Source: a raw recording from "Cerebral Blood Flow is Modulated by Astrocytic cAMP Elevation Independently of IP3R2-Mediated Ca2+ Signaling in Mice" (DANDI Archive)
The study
Astrocytes wrap the brain's blood vessels. The authors ask whether a rise in astrocyte cAMP changes vessel diameter, and whether this needs calcium release through IP3R2. In test mice, astrocytes carry bPAC, an enzyme that makes cAMP under blue light.

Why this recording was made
It is one of many, not chosen for what it shows, and may be uneventful. It belongs to the control group for the bPAC mice: an awake male C57BL/6j mouse, 11 weeks old, given a 1 s blue-light pulse. Somatosensory cortex is seen from above with a one-photon macroscope. Left: fluorescence of Pink Flamindo in astrocytes, brighter as cAMP rises; vessels are dark and single cells are not resolved. Right: smoothed change from the first 18 s (mid-grey none, white brighter, black dimmer; -12% to +12%). Blue light is on from 18.9 to 19.9 s; the even flash then is light leaking into the camera. The clip runs 0 to 119.2 s, 150 frames about 0.8 s apart, each averaging 4 raw frames. Blood volume, movement and bleaching also alter brightness; motion and bleaching are uncorrected. Scale is not recorded, and the view may be rotated or mirrored.

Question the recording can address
Does brightness over the cortex or vessels change after the blue-light pulse in a control mouse, and if so when and where?

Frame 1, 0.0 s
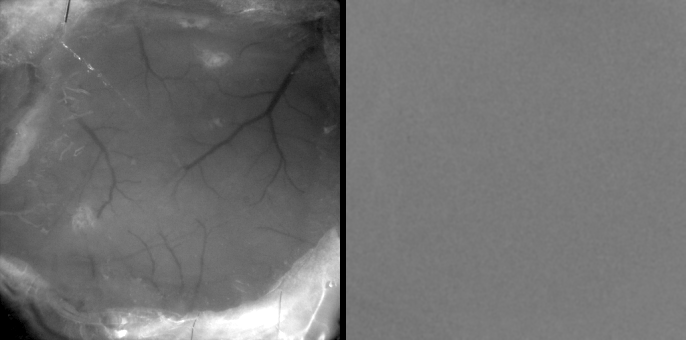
Astrocytes tile this awake mouse's somatosensory cortex and wrap its vessels with their endfeet, so their chemistry can influence vascular tone. They carry Pink Flamindo, which brightens when it binds cAMP, and the diffuse glow between the vessels pools the signal from many cells and their fine processes. The pial vessels stand out as dark, tapering trees because blood contains no sensor and haemoglobin absorbs light; this view alone does not separate arteries from veins. In other work, prolonged noradrenaline release during sustained vigilance raises astrocyte cAMP through beta-adrenergic receptors, whereas a brief startle does not do so detectably (PMC6981284). Vessel calibre follows smooth muscle and pericyte tone, set by neurons, astrocytes and endothelium.

The blue pulse will test what light does by itself. As a control, this mouse presumably lacks working bPAC, so light should not drive cAMP synthesis. Blue light can nevertheless dilate arterioles in unmodified cortex (PMC5290324), and might alter the sensor directly, so a later change would not by itself mean cAMP.

For now the tissue is near its resting level: the change map is almost evenly mid-grey across parenchyma and vessels, with no vessel outlines or local hot spot. That means little departure from the baseline average, not that cAMP is absent.

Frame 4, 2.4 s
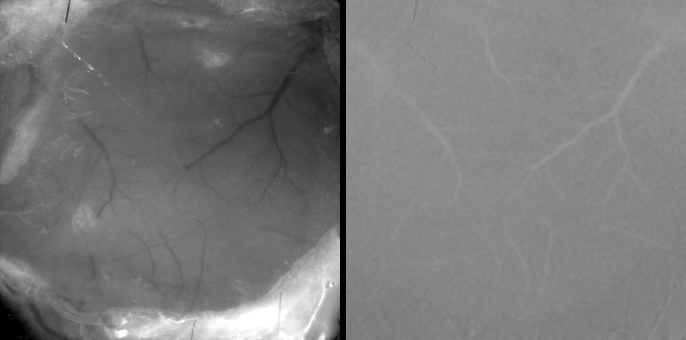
The cortical circulation shifts on its own, about 16 s before any blue light. All the pial trees brighten together against baseline, faintly by 0.8 s and clearly by 1.6 to 2.4 s, when the largest trunk stands nearly 2% up. The parenchyma rises by less than 1%, unevenly, more toward one end of the cortex than the other.

Such a synchronous change, strongest over vessels, points to blood absorbing less light rather than to local cAMP rises. The vessels may be holding less blood after mild constriction, or their haemoglobin may be better oxygenated, since deoxyhaemoglobin absorbs more red light. A small movement accompanies it: faint paired edges appear along the speckled line and at the window margin, and the tissue shifts by a small fraction of a pixel. The vessels fill evenly without such edges, so the shift does not create their signal, but a twitch or brief arousal could have driven both. Endfoot cAMP cannot be excluded, but the signal fills the vessel paths. Bleaching would dim the tissue.

The faint parenchymal rise could be cAMP or less capillary blood. Any response to the pulse must exceed such fluctuations.

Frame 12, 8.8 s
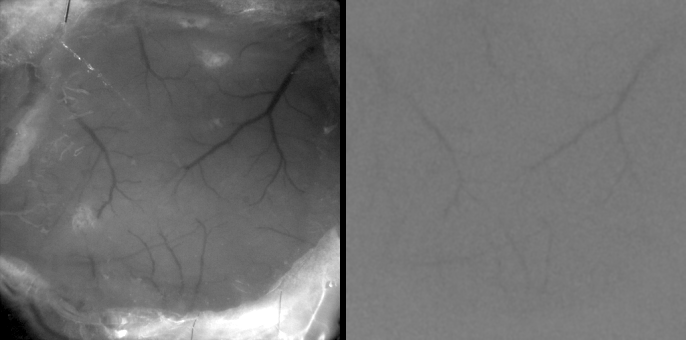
The circulation now swings the other way, still before any blue light. The vessels lose contrast from 3.2 s, partly because the parenchyma comes up to meet them: it climbs evenly to about 1% above baseline by 6.4 to 7.2 s, while the largest trunk regains nearly its earlier level at 6.4 s. Then everything reverses quickly. By 8.0 s some distal branches are darker than the tissue, and by 8.8 s the trunks lie more than 1% below baseline. Fine branches also stand out more clearly against the cortex.

The blood is therefore absorbing more light, probably because the vessels have dilated and hold more of it, or because it is less oxygenated. A reversal over seconds across separate trees fits slow vasomotion or a shift in arousal, though half a swing cannot establish a rhythm. The parenchyma follows the vessels both up and down, and tissue beyond the window does so more weakly. Capillary blood volume or illumination could explain this without any change in astrocyte cAMP. Bleaching alone would not single out vessels.

Since the baseline averages the first 18 s, the earlier brightening and this dimming are partly two sides of one fluctuation around that mean.

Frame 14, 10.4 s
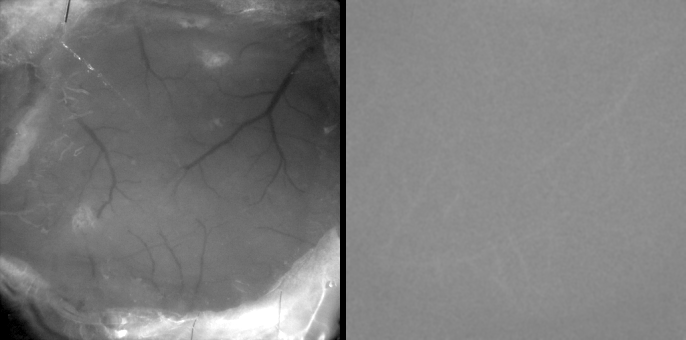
The circulation reverses again, still more than 8 s before the blue pulse. The dimming along the pial trees has almost gone by 9.6 s, and by 10.4 s the largest trunk and several of the smaller vessels lie slightly above baseline, so their blood is absorbing less light again. The dip lasted only about 2 s, shorter than the brightening before it. That weakens the earlier suggestion of slow vasomotion and favours an irregular disturbance, such as a brief arousal or a movement-linked shift in blood volume, though behaviour is not visible here.

The parenchyma has also brightened, evenly across the cortex and by nearly as much as the vessels. Emptier or better-oxygenated capillaries could cause this, as could a small change in illumination. A widespread astrocyte cAMP rise is possible, but a switch from below to above baseline within 1.6 s, in step with the vessels, looks more haemodynamic.

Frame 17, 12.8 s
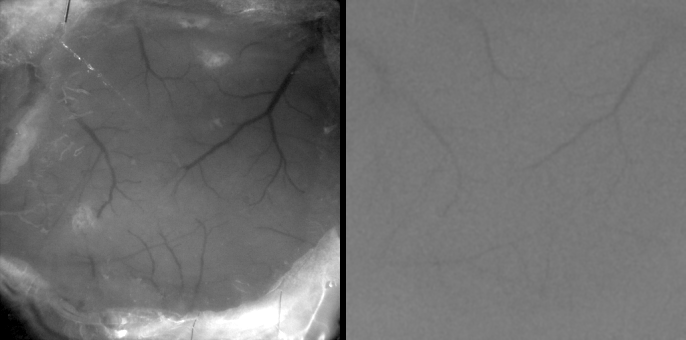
The circulation dims again, still about 6 s before the blue pulse, so the brightening at 10.4 s did not last. By 11.2 s the pial trunks merely match the surrounding tissue, both still more than 1% above baseline; by 12.0 s the trunks are clearly below it, while the parenchyma has only just lost its brightness. The parenchyma drops evenly below baseline by 12.8 s, as the large trunks stay dark.

Pial vessels leading the tissue suggests that surface vessels dilate and fill first, with capillary blood volume rising shortly after; a small even fall in illumination could also contribute to the parenchymal part. The small branches near one window edge are darkest at 12.0 s, and a long, faint vessel crossing that region stands out at 12.8 s, perhaps because different vessel classes fill in turn. A fall in astrocyte cAMP need not be involved.

A second dip about 4 s after the first makes recurrent vasomotion plausible again, though faster than the roughly 0.1 Hz usual in other work; repeated arousal or movement remains possible.

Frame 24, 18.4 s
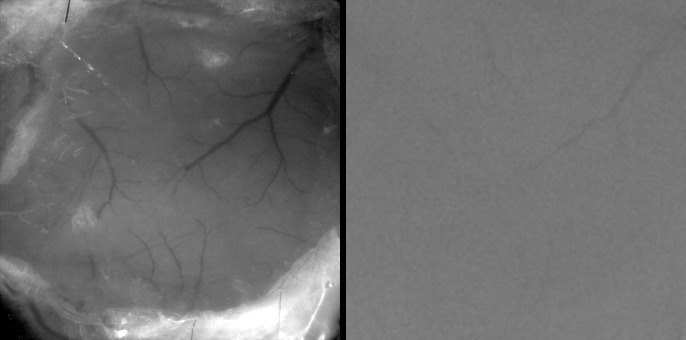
The circulation settles back toward its resting level just before the blue pulse. The pial trees remain dim through 13.6 s, then fade from 14.4 s. By 18.4 s only the largest trunk and traces of other vessels are still faintly below baseline, so their blood is absorbing slightly more light than average. Dilated vessels are probably returning toward resting calibre, or their blood is reoxygenating, over several seconds.

This slower recovery does not rebound above baseline as the first dip did, so it weakens the case for regular vasomotion and fits better with irregular arousal or movement.

The parenchyma stays evenly and slightly below baseline. Some extra capillary blood could remain, but bleaching would also leave the end of the baseline window below its mean; a small fall in astrocyte cAMP is possible but not needed. With no local hot spot, the tissue enters the pulse quiet but slightly dim, so a small later brightening could be mere recovery.

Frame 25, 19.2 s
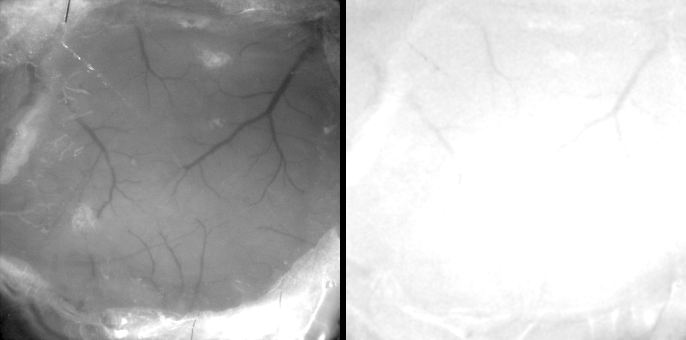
The blue light is now reaching the cortex, and the jump in brightness is the lamp rather than a cell response. Within one 0.8 s step the whole field, including tissue around the window, rises far above baseline. It goes off the top of the map (+12%) over the central cortex, so any concurrent cAMP or blood change is hidden.

The flash is not fully even: the pial trunks rise less than the parenchyma beside them. Light added uniformly at the camera would raise the dark vessels by a larger percentage, so much of the extra light probably comes back from the tissue, as scatter or blue-excited fluorescence, and is absorbed by haemoglobin on the way. The slight vessel dimming already present at 18.4 s may contribute, but new dilation is not needed and would be unusually fast. The stronger central gain probably reflects the beam's profile. Whether light acts on astrocytes or vessels can be judged only once it is off.

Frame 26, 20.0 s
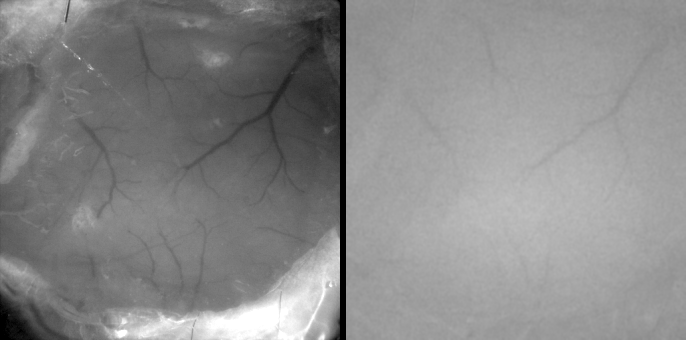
The cortex shows no separable response yet, because the remaining brightness is probably the tail of the lamp flash. The blue light ended at 19.9 s, and this averaged frame likely still contains the last fraction of the pulse. The excess has fallen to a few percent within one step, but it keeps the flash's profile, strongest over the central cortex and extending onto tissue outside the window. An astrocyte cAMP rise should be confined to sensor-bearing tissue, and without bPAC there is no expected source of one, though a small contribution cannot be excluded.

The pial trunks and finer branches remain less bright than the parenchyma but not clearly below baseline. Haemoglobin absorbing the residual light, together with the slight vessel dimming present before the pulse, could explain this. Early dilation is possible, but light-evoked dilation in other work usually develops over the following seconds, so the frames after the lamp is fully off will be the real test.

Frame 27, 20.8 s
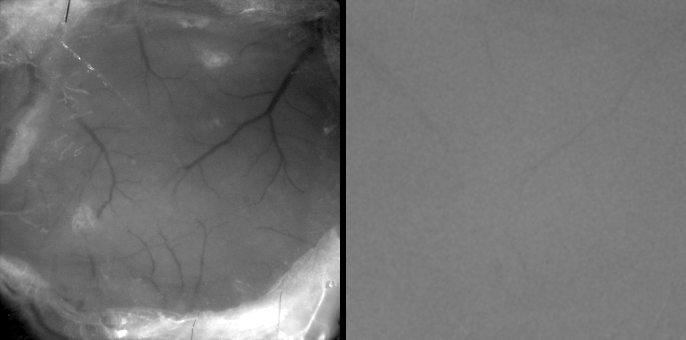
With the lamp now off, the cortex is back close to its pre-pulse state, apart from a faint remnant of the flash. Within one 0.8 s step the parenchyma falls slightly below baseline, but over the central cortex, where the flash was strongest, it stays about half a percent to nearly one percent brighter than just before the pulse. This remnant copies the flash's profile. The sensor itself is one explanation: Pink Flamindo is built on mApple (PMC5544736), and other mApple-based sensors glow for hundreds of milliseconds after blue light without their ligand (PMC11095934). A trace of cAMP is possible but not needed. No rise of the kind bPAC drives is present; in a bPAC mouse of the same dataset, the cortex at this point is about 13% above baseline.

The vessel contrast fades along with the lamp, as expected if haemoglobin was absorbing its light. Only faint dark traces remain along the largest trunk and a few other vessels, much as at 18.4 s, so they probably reflect the earlier, incomplete recovery rather than new dilation. A slower light-evoked dilation could still develop over the coming seconds.

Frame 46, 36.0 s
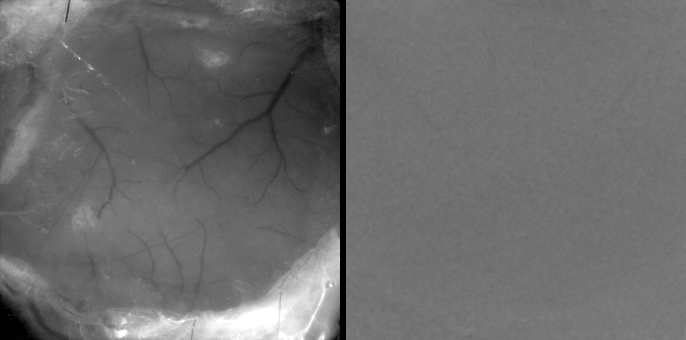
The cortical circulation resumes small, reversible fluctuations over the 16 s after the pulse, without a sustained dilation. The flash's remnant is essentially gone by 21.6 s. The first clear vascular change is a brightening, not a dip: at 24.8 s the largest trunk, its branches and the separate trees all lighten together against the tissue, so blood absorbs less light for a frame or two through mild constriction or better oxygenation. They turn faintly dark at 26.4 s and again from 30.4 to 32.0 s, and almost vanish by 33.6 s. The dips probably reflect slight dilation or lower oxygenation. Both directions lie within the range seen before the pulse, and light-evoked dilation should have darkened the vessels rather than lightened them at 24.8 s. A weak contribution cannot be excluded from one trial.

Astrocytes show no brightening that would suggest a cAMP rise. The parenchyma instead ends evenly about 1.3% below baseline, including some dimming beyond the window. Gradual bleaching could explain the underlying decline, but the partial rebound between 31.2 and 33.6 s requires a reversible influence too, probably capillary blood volume or illumination. A widespread fall in cAMP is possible but has no specific support here.

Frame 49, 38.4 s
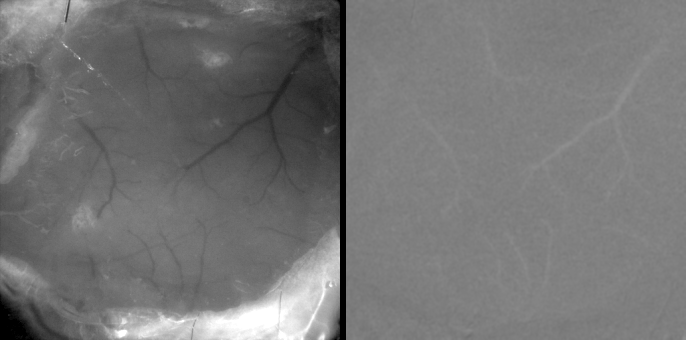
The pial circulation swings to absorbing less light about 18 s after the pulse. The trees show almost no contrast until 36.8 s, then all brighten together at 37.6 s. Fine distal branches are nearly as distinct as the trunks at first, but by 38.4 s the largest trunk is the clearest. Mild constriction, leaving less blood in these vessels, or better oxygenation would explain this; it is the opposite of a dilation.

The parenchyma lags by about one frame, lifting evenly to around baseline at 38.4 s. Surface vessels also led the tissue in the dip before the pulse, so capillaries probably empty or reoxygenate slightly later, although illumination may contribute to so even a shift. A broad astrocyte cAMP rise is possible, but would not favour blood-filled paths. This rebound weakens my earlier suggestion that bleaching caused much of the parenchymal decline. Because the swing resembles the one at 2.4 s, it is probably spontaneous rather than light-evoked.

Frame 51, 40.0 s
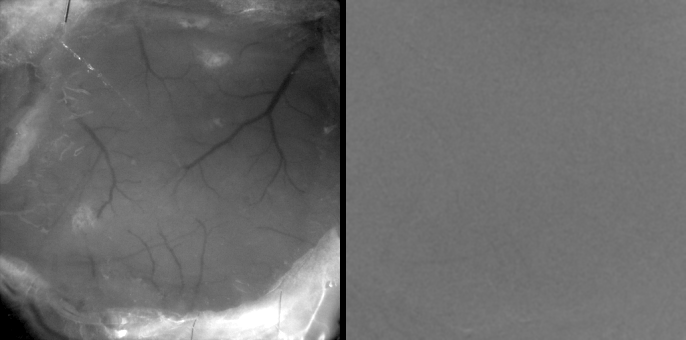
The brief fall in blood absorption ends, and the circulation swings back past baseline. The pial brightening, present from 37.6 s, has almost gone by 39.2 s. By 40.0 s a few small branches, along with the long, faint vessel near the window edge that stood out at 12.8 s, are slightly darker than their surroundings, while the largest trunk merely matches the tissue. The vessels probably relax and refill, or their blood loses oxygen. The lack of clear trunk dimming argues against strong pial dilation.

The parenchyma dims evenly in two steps to below baseline, including beyond the window. Refilling capillaries could contribute, but so even a change also fits lower illumination; a fall in astrocyte cAMP is not needed.

This brightening lasted only about 2 s, so it resembles the swing at 2.4 s in layout, not duration. Its quick reversal still favours a spontaneous fluctuation over a sustained response to the pulse.

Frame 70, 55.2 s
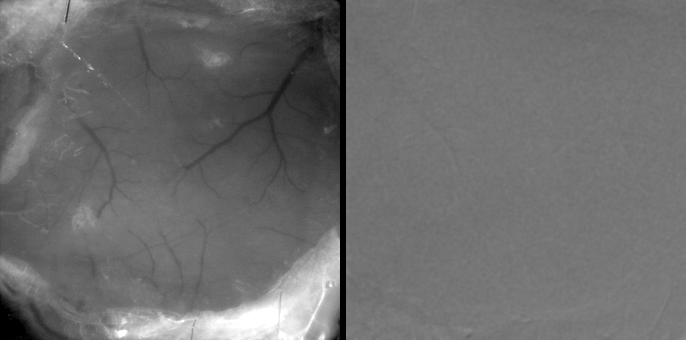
The cortex shows only weak, shared fluctuations from 20 to 35 s after the pulse, with neither a sustained dilation nor a cAMP-like rise. The parenchyma lifts toward baseline around 41.6 to 42.4 s, dims to nearly 2% below it at 44.0 s, then wavers 1 to 1.6% below. These shifts extend evenly beyond the window, though smaller there, so they fit illumination, bleaching or capillary blood volume better than astrocyte signalling, and a lasting widespread cAMP increase of detectable size is unlikely.

The largest trunk and the smaller trees darken faintly together at 44.0 to 44.8 s, a dip about as weak as that at 31.2 s and soon gone. The trunk of the smaller tree nearer the window edge also returns as a thin dark trace at 50.4 and 55.2 s, weaker in between. Slight dilation or lower oxygenation could be confined to that vessel. By 55.2 s, however, a faint lighter rim borders it, and paired edges mark the window margin; the tissue has drifted slowly by a small fraction of a pixel, so a small brain or head shift is at least as likely. With no sustained or growing vessel darkening, light-evoked dilation has no clear support.

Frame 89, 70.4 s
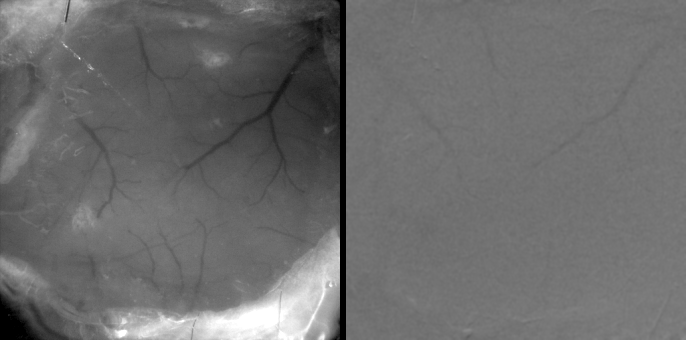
The cortical circulation resumes its coordinated swings about 40 to 50 s after the pulse. The pial trees are faintly dark at 60.0 s, reverse by 62.4 s, and stay brighter than the tissue for about 5 s, with peaks at 64.0 and 66.4 s. At both peaks the largest trunk lies about half a percent above baseline, so its blood is absorbing less light through mild constriction or better oxygenation. This contrast has nearly gone by 68.0 s, and by 70.4 s the largest trunk and those of two smaller trees are dark, as if the vessels had relaxed and refilled. The tissue shifts very slightly as the brightening begins, as it did at 2.4 s, so a small movement may accompany the onset. The signal fills the vessel paths without paired edges, so the shift does not create it.

The parenchyma is brightest at 67.2 to 68.0 s, just after the second pial peak, then falls below baseline. Surface vessels again lead the tissue, which fits delayed capillary changes, although an even shift in illumination could contribute. An astrocyte cAMP rise would not be expected to vanish so quickly.

The two dips, about 10 s apart, fit roughly 0.1 Hz vasomotion, but a single cycle cannot establish it. Similar swings before the pulse favour spontaneous activity.

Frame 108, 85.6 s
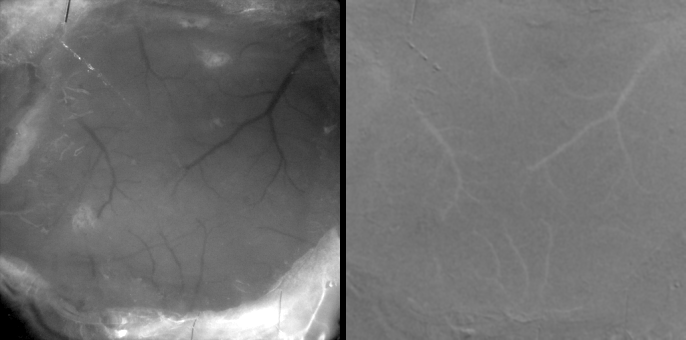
The cortical circulation makes another strong swing about 66 s after the pulse ended, comparable with that at 1.6 to 2.4 s. The largest pial trunk first hovers at or just below the tissue, faintly dark at 75.2 and 78.4 s, almost blank at 80.8 s and darker again at 83.2 s. At 84.8 s all the trees, including fine branches, turn brighter than the tissue, and by 85.6 s the trunk lies slightly above baseline. Their blood probably absorbs less light, through brief constriction or better oxygenation.

Movement accompanies it: at 84.8 to 85.6 s the tissue makes the largest sideways shift so far, still only about a tenth of a pixel, on top of a slow drift that has built paired edges at the window margin and along a speckled line. The vessels fill symmetrically without such edges, so sideways shift alone does not explain them, but slight defocus could lighten every vessel at once. A twitch or bout of activity could cause both, though behaviour is unseen. In other work locomotion dilates cortical arteries (PMC7556878), while large draining veins first lose blood (PMC11931294), so noradrenergic constriction is not the only reading.

The parenchyma lifts modestly, more toward some margins, and stays below baseline; this is not clear evidence of cAMP. The irregular dips weaken my suggestion of 0.1 Hz vasomotion, and the long delay argues against a light response.

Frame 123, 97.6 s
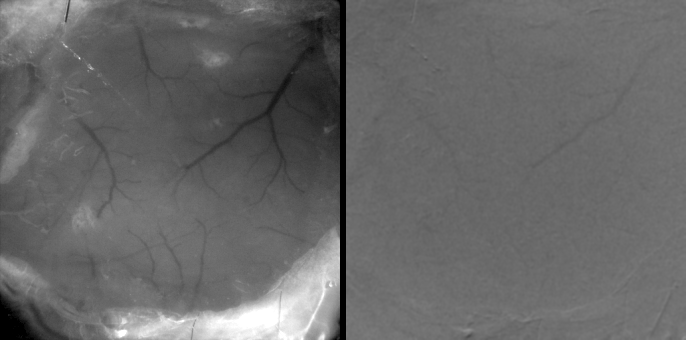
The cortical circulation comes down from its long swing and overshoots, with blood absorbing more light by about 78 s after the pulse. The pial brightening weakens by 88.0 s and nearly vanishes by 89.6 s, recovers partly at 91.2 to 93.6 s, then is lost by 96.0 s, so this bright phase lasts about 11 s, the longest of the recording so far. By 97.6 s the largest trunk is faintly dark, with traces in two smaller trees. The vessels probably relax and refill in an uneven return, or their blood loses oxygen.

The parenchyma stays within about half a percent of baseline through 95.2 s, outlasting the first vessel peak, then falls evenly to about 2% below it within 2.4 s, with a smaller fall beyond the window. In other work astrocyte cAMP peaks tens of seconds into sustained noradrenaline release and then decays slowly (PMC6981284), so this quick, widespread fall better fits capillary blood volume or illumination.

The sideways shift reverses by 86.4 to 87.2 s while the vessels stay bright for several more seconds. Movement may therefore mark the start of this swing but does not sustain it, which weakens, without excluding, my suggestion of defocus. The paired edges that persist reflect the slow drift.

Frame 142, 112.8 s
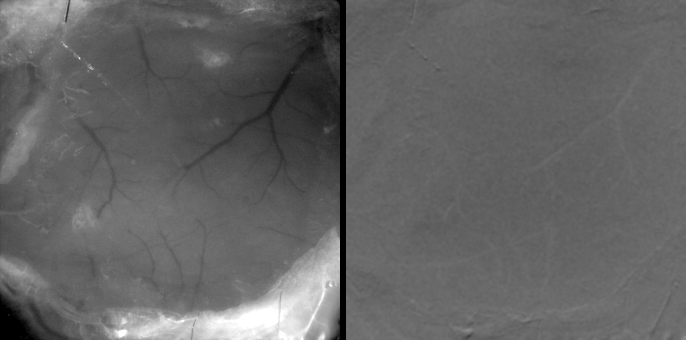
The cortical circulation holds in a mild, blood-rich or less oxygenated state for about 13 s, then swings the other way. The largest pial trunk stays faintly darker than the tissue from 97.6 to 110.4 s, weakening at 100.0 s. Its dark trace is thin and stronger along one side, so slight dilation at the vessel edge or the slow drift could each contribute. By 112.8 s that trunk, its side branch and fine branches of the separate trees stand out brighter than the tissue, although all remain more than 2% below baseline. Their blood is beginning to absorb less light, through mild constriction or better oxygenation. So coordinated a reversal, 93 s after the pulse, again looks spontaneous.

The parenchyma does not rise with the vessels. It dims gradually and is still about 2.6% below baseline at 112.8 s, slightly more over the central cortex, with faint darker patches. Delayed capillary emptying would fit the earlier vessel lead, while bleaching, strongest under the brightest illumination, could explain the slow decline. A modest fall in astrocyte cAMP is possible, but there is no sign of a rise.

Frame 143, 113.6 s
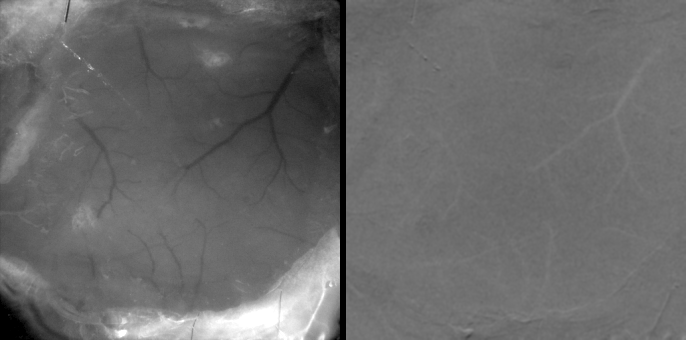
The cortical circulation continues its swing toward absorbing less light, about 94 s after the pulse ended. Within one 0.8 s step the largest pial trunk, its side branch and the fine branches of the separate trees gain contrast against the tissue, as does the long, faint vessel near the window edge. The trunk itself rises by about 1.4% but still lies 1% below baseline. The change fills the trunk's width, most strongly toward its thick end, so it fits less blood through mild constriction, or better oxygenation, rather than a shift of its walls. The paired edges along the speckled line barely change, so new movement is unlikely.

The parenchyma now lifts too, evenly and by about 1%, most of the trunk's own gain, and tissue beyond the window rises about half as much. It remains below baseline. Delayed capillary emptying or illumination could explain this, and bleaching alone cannot; a small cAMP rise is not separable.

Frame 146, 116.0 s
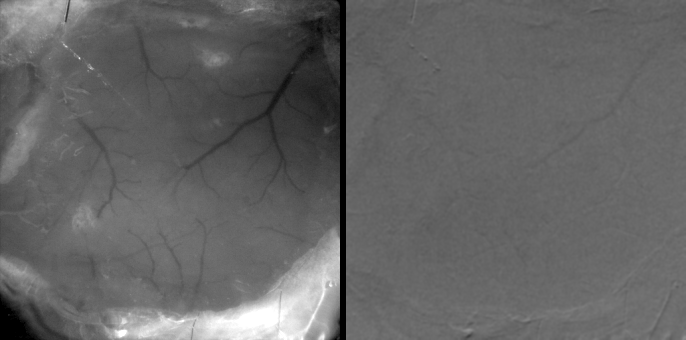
The cortical circulation ends its brief low-absorption phase and swings back, about 96 s after the pulse ended. The pial brightening weakens by 114.4 s and is almost gone by 115.2 s. By 116.0 s the largest trunk and a few fine branches are faintly darker than the tissue, so the vessels are probably relaxing and refilling, or their blood is losing oxygen. The long, faint vessel near the window edge peaks at 114.4 s, one frame after the largest trunk, and is still light at 115.2 s. It outlasted the trunks in the same way near 68.0 s, so vessel classes may change in turn, and it may be a vein following arteries. In other swings, however, as at 38.4 s, it did not trail the trunks, so the delay is not consistent.

The parenchyma holds through 115.2 s, then dims, again after the surface vessels. A diffuse, slightly darker band also develops beside the smaller tree nearest the window edge. Local blood volume, slight movement or uneven illumination could cause it, and a fall in astrocyte cAMP cannot be singled out. The 2 to 3 s swing resembles the one at 37.6 s, favouring spontaneous activity over a late response to light.

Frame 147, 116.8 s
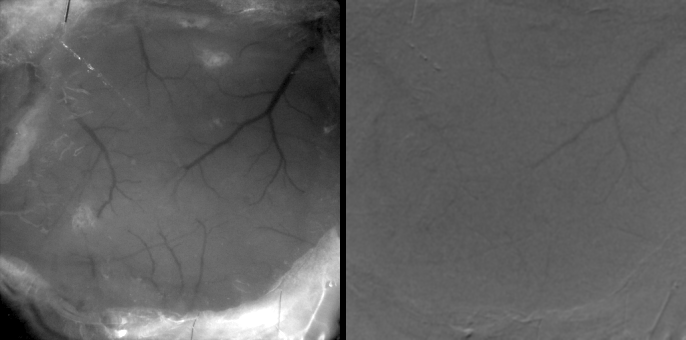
The cortical circulation moves fully into its blood-rich or less oxygenated phase, about 97 s after the pulse ended. Within one 0.8 s step the largest pial trunk darkens further and its side branch joins it, along with the trunk of the smaller tree near the opposite margin and fine branches of the separate trees. The darkening fills much of the main trunk's width, and the paired edges along the speckled line barely change. Extra blood through dilation and refilling, or lower oxygenation, therefore fits better than a shift. The long, faint vessel near the window edge, still bright at 114.4 s, is now faintly dark too, consistent with a later turn.

The parenchyma dims evenly, including beyond the window, so illumination probably contributes alongside fuller capillaries. The darker band noted at 116.0 s now stands out less, which weakens a local blood or cAMP change there. With similar dips before the pulse, this one still looks spontaneous, and astrocytes show no cAMP-like rise.

